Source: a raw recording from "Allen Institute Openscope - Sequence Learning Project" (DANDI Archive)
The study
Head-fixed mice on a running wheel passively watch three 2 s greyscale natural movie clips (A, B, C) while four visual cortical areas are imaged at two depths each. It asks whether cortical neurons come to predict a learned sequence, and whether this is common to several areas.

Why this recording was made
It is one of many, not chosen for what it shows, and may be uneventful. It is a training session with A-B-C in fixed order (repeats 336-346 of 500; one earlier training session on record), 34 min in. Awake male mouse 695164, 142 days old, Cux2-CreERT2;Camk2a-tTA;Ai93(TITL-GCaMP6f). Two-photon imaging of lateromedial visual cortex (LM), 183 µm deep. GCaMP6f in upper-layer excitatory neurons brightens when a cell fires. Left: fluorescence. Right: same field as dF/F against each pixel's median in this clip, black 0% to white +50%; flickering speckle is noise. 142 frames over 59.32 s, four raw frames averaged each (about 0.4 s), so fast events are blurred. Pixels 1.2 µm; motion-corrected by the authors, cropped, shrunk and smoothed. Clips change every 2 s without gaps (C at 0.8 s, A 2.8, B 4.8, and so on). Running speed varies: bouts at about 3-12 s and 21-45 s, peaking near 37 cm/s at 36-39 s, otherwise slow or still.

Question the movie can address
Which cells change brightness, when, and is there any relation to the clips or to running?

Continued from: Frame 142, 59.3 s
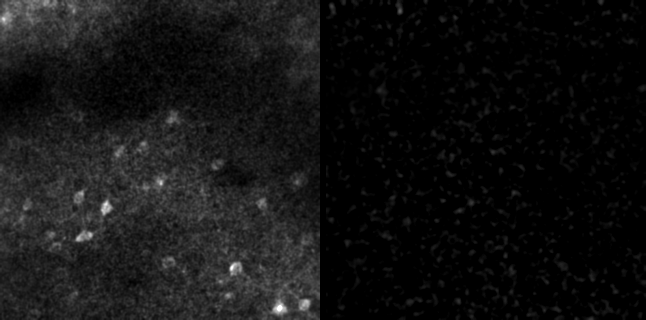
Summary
Excitatory neurons in layer 2/3 of LM fire in brief, sparse bursts; calcium enters during spikes, often fills the dendrites, and clears from them before the soma. Each moment of the repeating clips recruits only a few cells. The lower left corner soma rose in all ten C clips, peaking about 0.8-1.3 s after onset (8.0, 13.9, 19.8, 37.9, 56.0 s). The elongated cell followed in eight of the ten, usually about 0.4 s later (8.4, 38.3, 44.2 s). The left shadow-edge soma rose in all ten B clips, weakly at 48.0 s, and early in six of ten As. Weaker cells marked other moments, such as a dim soma rising 1.1-1.5 s into seven of ten As (4.2, 28.2, 40.4 s). Less predictable cells joined during running, such as two at 43.8 s. After running ended, activity became sparser, but the corner and edge cells still fired at their usual moments (50.1, 53.9 s).

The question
Largely yes for which cells and when. Several cells are locked to the clip cycle, and the corner and edge cells burst strongly with running (32.0, 35.8 s) and without it (13.9, 17.7, 19.8 s). A relation to running is not established: the soma above the shadow fired near B's onset in five of six running Bs (5.0, 11.4, 23.1, 29.0, 35.3 s) and in no slow B, but bouts were few, confounded with time, and clipping hides gain changes.

This movie alone cannot separate vision from prediction. A recording of the same field six days earlier, before training and in random order with the mouse still, helps. There the corner soma rose 1.6-2.3 s after all nine B onsets, whether B, C, A or grey came next, and the elongated cell soon after C's onset even after grey. That favours visual drive already present before training. However, responses here come about 1 s later, relative to the recorded clip times, than in those of the next day's session, and the random session agrees with the latter. A shift shared by the whole field suggests mismatched timing between recordings, so naming the driving clip, and any short lag at a switch, is uncertain by about 1 s.

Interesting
1. The left shadow-edge soma also rose 0.3-0.8 s into six A clips (9.3, 15.6, 27.3, 39.5, 45.4, 57.2 s). A feature shared by A and B could drive it, or early-A firing could reflect sequence context. Moderate confidence. Present A alone and in shuffled order, and map its receptive field.

2. The elongated cell burst after the corner soma in most C clips. Successive visual preferences are likelier than a direct connection: 0.4 s far exceeds a synaptic delay, and in the random-order session each could fire without the other. The order is fairly sure. Shift or slow the clips while imaging faster, and photostimulate the corner cell.

3. A process at the left edge, with a dim soma at its end, brightened near four C-to-A switches (8.8, 32.8, 38.7 s; faintly 26.9 s), all during running, but not at 44.6-45.0 s. It is probably that soma's dendrite, perhaps carrying input linked to the switch. Low confidence: few events. Image a wider field and volume, and replace or omit A.

